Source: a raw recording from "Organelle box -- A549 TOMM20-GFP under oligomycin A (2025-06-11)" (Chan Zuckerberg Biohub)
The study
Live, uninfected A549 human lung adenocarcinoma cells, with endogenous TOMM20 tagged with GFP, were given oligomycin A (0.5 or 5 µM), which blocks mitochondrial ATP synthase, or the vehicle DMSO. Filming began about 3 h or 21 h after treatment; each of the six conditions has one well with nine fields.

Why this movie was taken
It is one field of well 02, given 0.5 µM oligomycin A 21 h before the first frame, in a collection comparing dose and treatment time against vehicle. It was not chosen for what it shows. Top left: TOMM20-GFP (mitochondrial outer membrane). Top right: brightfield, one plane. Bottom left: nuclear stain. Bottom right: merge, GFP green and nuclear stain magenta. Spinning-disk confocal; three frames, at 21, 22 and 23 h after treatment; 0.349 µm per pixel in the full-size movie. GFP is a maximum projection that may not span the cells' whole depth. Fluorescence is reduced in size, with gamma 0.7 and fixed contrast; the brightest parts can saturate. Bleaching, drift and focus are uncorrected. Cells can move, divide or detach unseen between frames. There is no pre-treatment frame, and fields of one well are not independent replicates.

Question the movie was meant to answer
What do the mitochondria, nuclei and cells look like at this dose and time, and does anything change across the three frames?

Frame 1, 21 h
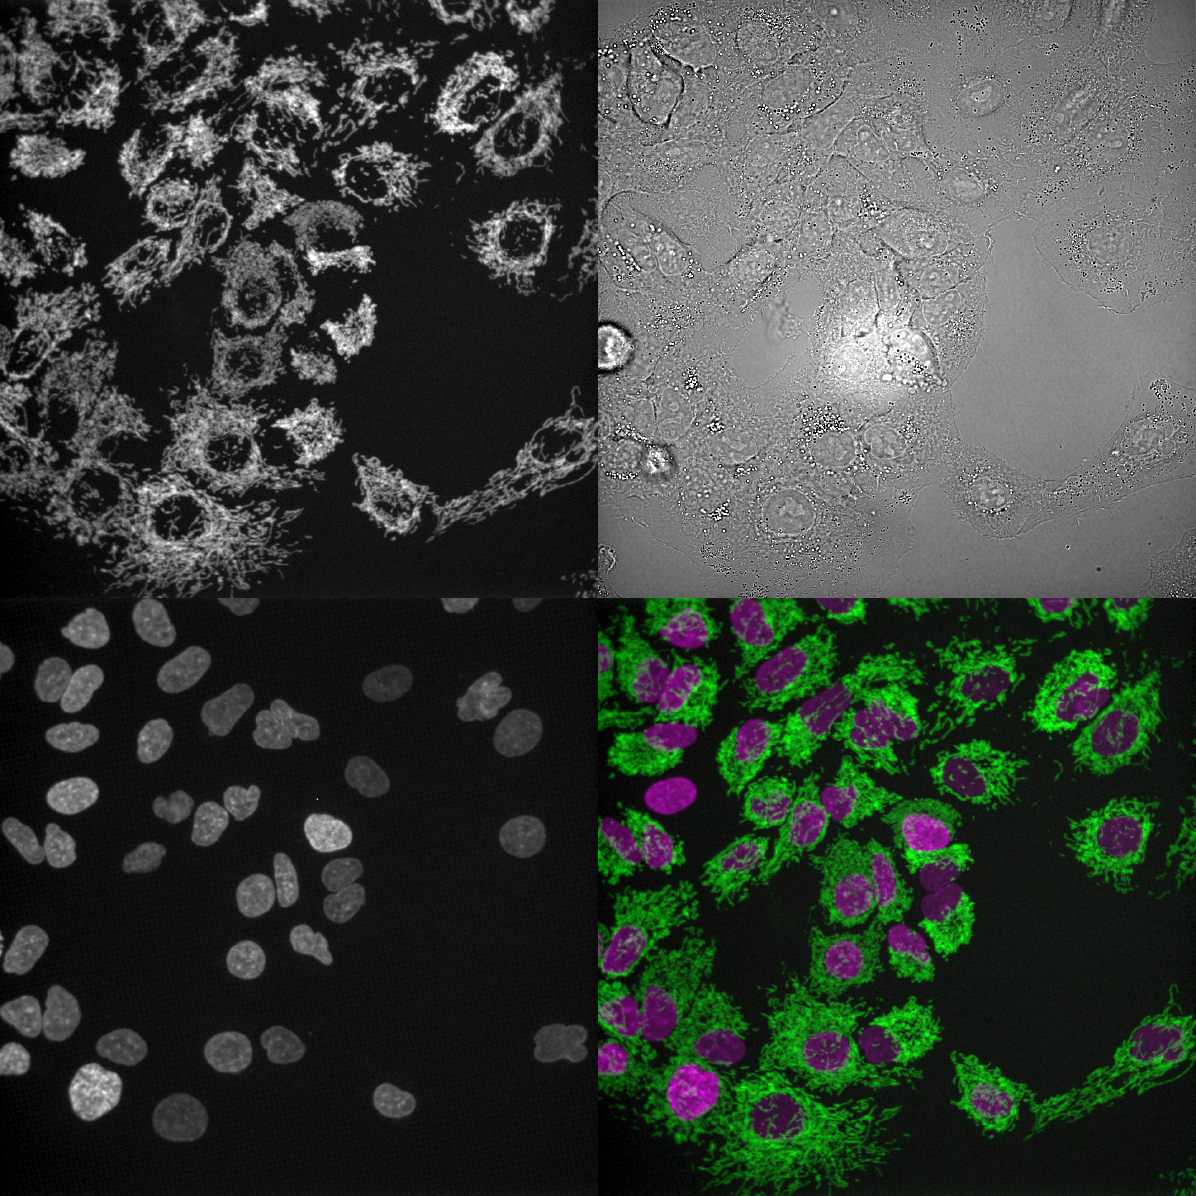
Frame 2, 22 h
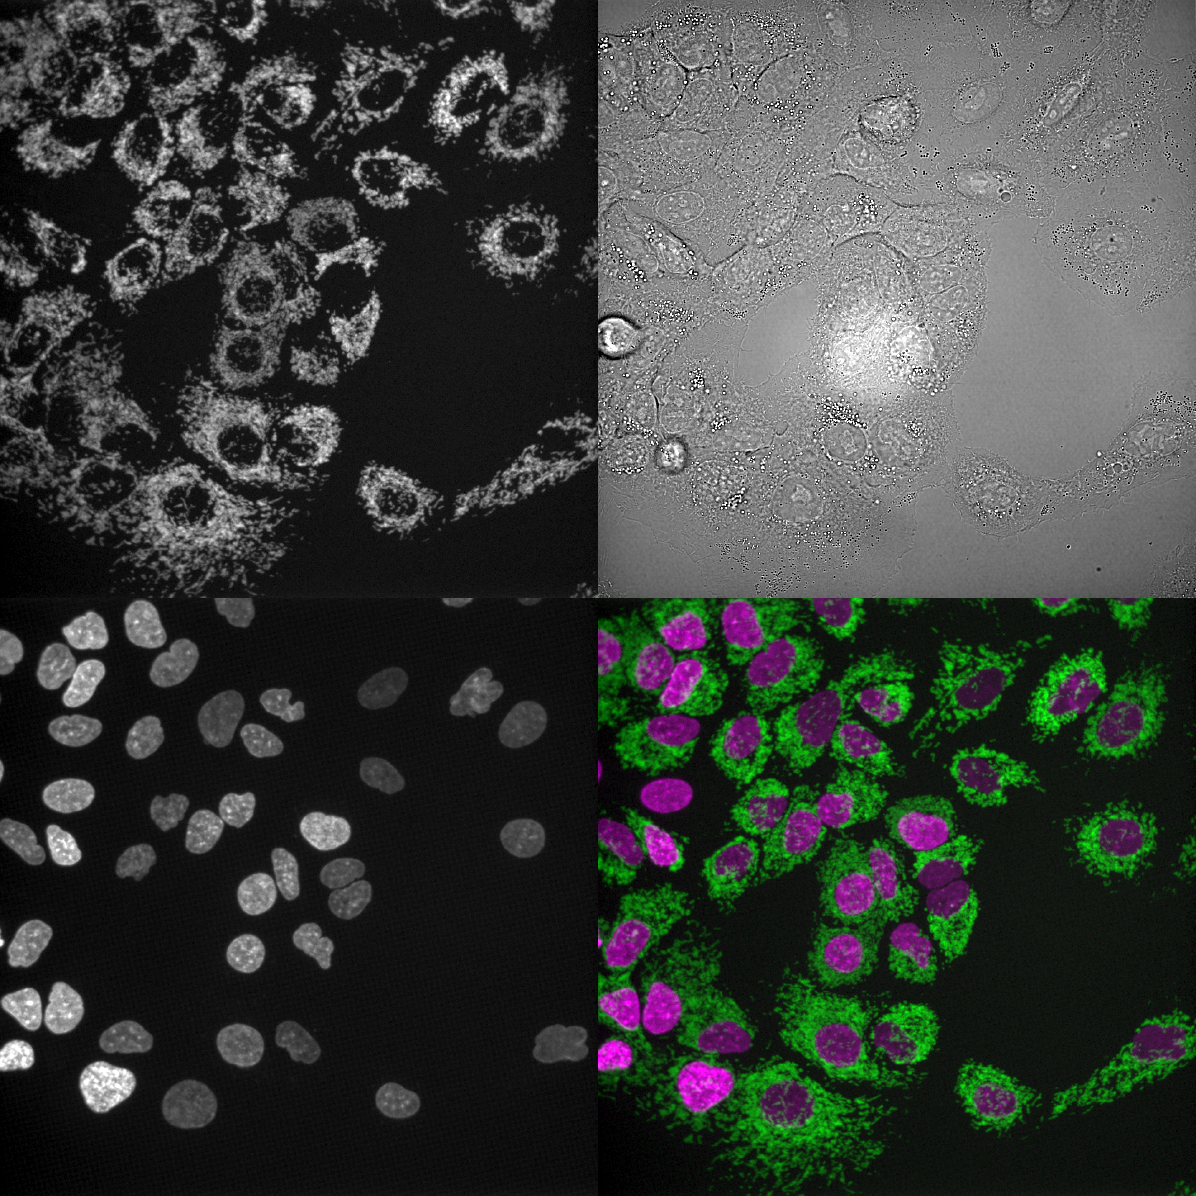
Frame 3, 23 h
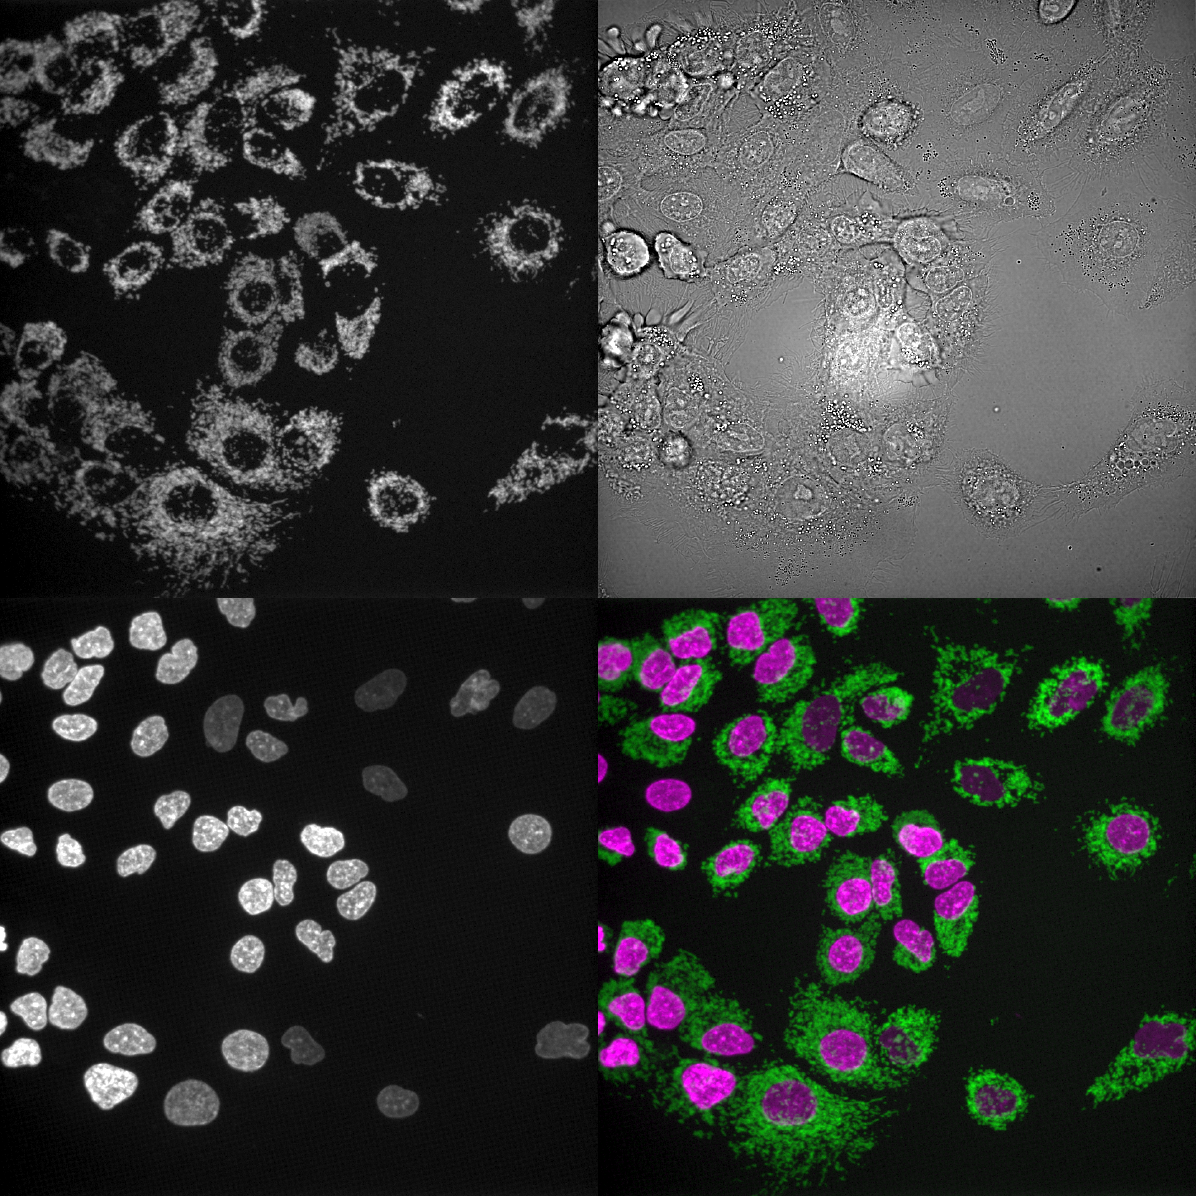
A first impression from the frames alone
Nuclear dye gain and cell rounding come apart in individual cells. Seen: the upper-middle cell stands tall and contracted in brightfield at 22 and 23 h, yet its lobed nucleus stays dim. The isolated right-hand cell stays spread and its nucleus brightens clearly by 23 h, and the flat TOMM20-dark cell also has a bright nucleus. Rounding is therefore neither necessary nor sufficient for the dye rise, which argues against nuclear compaction or height as the main cause. Inference: dye entry or export and actomyosin contraction are two separately triggered stress outputs, with thresholds that differ between cells.

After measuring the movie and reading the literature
Nuclear dye can rise without cell rounding
Among filmed lung cancer cells, 21 of 57 that stayed flat still more than doubled their nuclear dye in two hours, including 4 of 18 flat cells not given the drug, whereas rounding without a dye rise was rare, so the mismatch is probably ordinary cell-to-cell variation in dye handling and not a special drug response.

The mechanism in the claim, two separately triggered stress outputs, could not be tested: there is no named dye, inhibitor, ATP readout or z-stack. What can be tested is whether dye gain and rounding coincide, and the answer is asymmetric.

Flat cells often gain dye. Scored on brightfield crops without the nuclear channel, 21 of 57 flat cells more than doubled their integrated signal, in all six movies, including 4 of 18 in vehicle. The named right-hand cell is one: 2.48-fold at constant nuclear area. Rounding is therefore not necessary, and neither is oligomycin.

Rounding without gain is rare. The named upper-middle cell contracts between 21 and 22 h with no gain afterwards (240 then 208; with its overlapping neighbour +6% from 21 h) and is in focus. Two neighbours agree, but in all only 4 of 31 strongly contracted cells gained less than 1.3-fold: two here, two at 5 uM, and 0 of 18 in the other three fields of this well. The third named cell, TOMM20-dark and flat, was already bright and rose only 14%.

Gain and contraction are weakly linked overall (r=0.19, p=0.029, 144 cells) and strongly in field 000000 (rho 0.69). Cells cluster, so p values are optimistic. Independence is not shown; loose coupling is.

Could the data processing make this? Gamma was undone, saturation is slight, and unchanged neighbours in the same frame argue against lamp, display or bleaching. The record does not say whether the nuclear panel is a projection. Area times intensity is not a volume integral, so flattening along z could raise it without new dye; a 2-5-fold flattening seems unlikely but was not measured. Compaction does contribute at 5 uM (rho -0.52). Three hourly frames cannot give the order of events.

Median gain was 1.98-2.47 at 0.5 uM, 1.64 at 5 uM and 1.31 in one vehicle field: not dose-ordered, one well each.

The likeliest cause, inferred, is variable efflux of a Hoechst-type dye. Oligomycin restores Hoechst accumulation in ABCG2-expressing cells (PMC8121950), and A549 cells vary in ABCG2-linked efflux (PMC5113006). Slow loading and linked events with different timing remain open. What is left as new is a per-cell description, not a mechanism. Practically, a brighter nucleus in this collection should not be read by itself as rounding.

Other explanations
1. One linked sequence with different timing (about 20%). For: r=0.19 overall, 0.69 in 000000, rare contracted non-gainers. Against: 21 of 57 flat gainers, and the index cell stays contracted for about 1 h without gain. Three frames cannot separate order from independence.
2. Slow dye loading or equilibration that differs between cells (about 15%). For: vehicle gains (4 of 18 flat cells over 2-fold); gain falls with starting brightness in 001000 (rho -0.90) and 000000 (-0.60). Against: in the vehicle gainers most of the rise comes in the second hour (e.g. 0.120, 0.132, 0.342).
3. Imaging stress triggers both (compatible with the above; not a separate share). For: mitochondria fragment in vehicle too. Untested: no unexposed field.
4. Compaction, height or focus, including projection (under 5% as main cause in this well). For: in 5 uM the mean ratio falls with area ratio (rho -0.52, p=0.004). Against: constant area in most gainers; index cell in focus. Not excluded: flattening along z, since depth was not measured.
5. Display, lamp or bleaching: unchanged neighbours and flat background argue strongly against.
6. DNA content: fits the always-bright TOMM20-dark cell, not a change within 1 h.

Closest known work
Nearest: PMC8121950 (opened, passages read): oligomycin (5 uM) or rotenone restored Hoechst 33342 accumulation in 293T-ABCG2 cells, 2-deoxyglucose did not (flow cytometry). Same: oligomycin and nuclear dye gain. Different: overexpressing cells, population median, no time-lapse, no cell shape.
PMC5113006 (opened, passages read): A549 has a variable 2-20% Hoechst side population that tracks ABCG2, is dynamic and not genetically distinct. Same: cell line and dye heterogeneity. Different: no oligomycin, flow cytometry and modelling, no shape.
Not opened, search openings only: PMC2234429 (A549 side population), PMC3206937 (glycolysis block and ABC transporters), PMC3599614 (longitudinal Hoechst imaging in neurons).
What is left as new: only the per-cell description that dye gain and rounding are weakly linked in time-lapse A549 cells. I did not find that in print in eight searches.

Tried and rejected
Automatic brightfield edge contrast as a rounding measure: no correlation with gain in any field, but never validated on a visibly rounding cell, so not evidence either way.
First segmentation split or merged some nuclei; repeated. The tracker drops cells touching the edge or with large area change, including the index cell, so the most shrunken cells may be under-counted.
Scoring was by one scorer without the nuclear channel in view. The first three fields were scored sheet by sheet after I had seen the whole movie; the other three were shuffled together. It is not a fully blind test.
Spatial clustering of gain: Moran's I 0.11-0.30, p 0.02-0.08 in six movies; suggestive only, but it means cells are not independent and the p values are optimistic.
Brightfield is about 5% off scale and was registered (scale 0.951).
Searches on permeability kinetics and ATP depletion with blebbing found nothing closer.

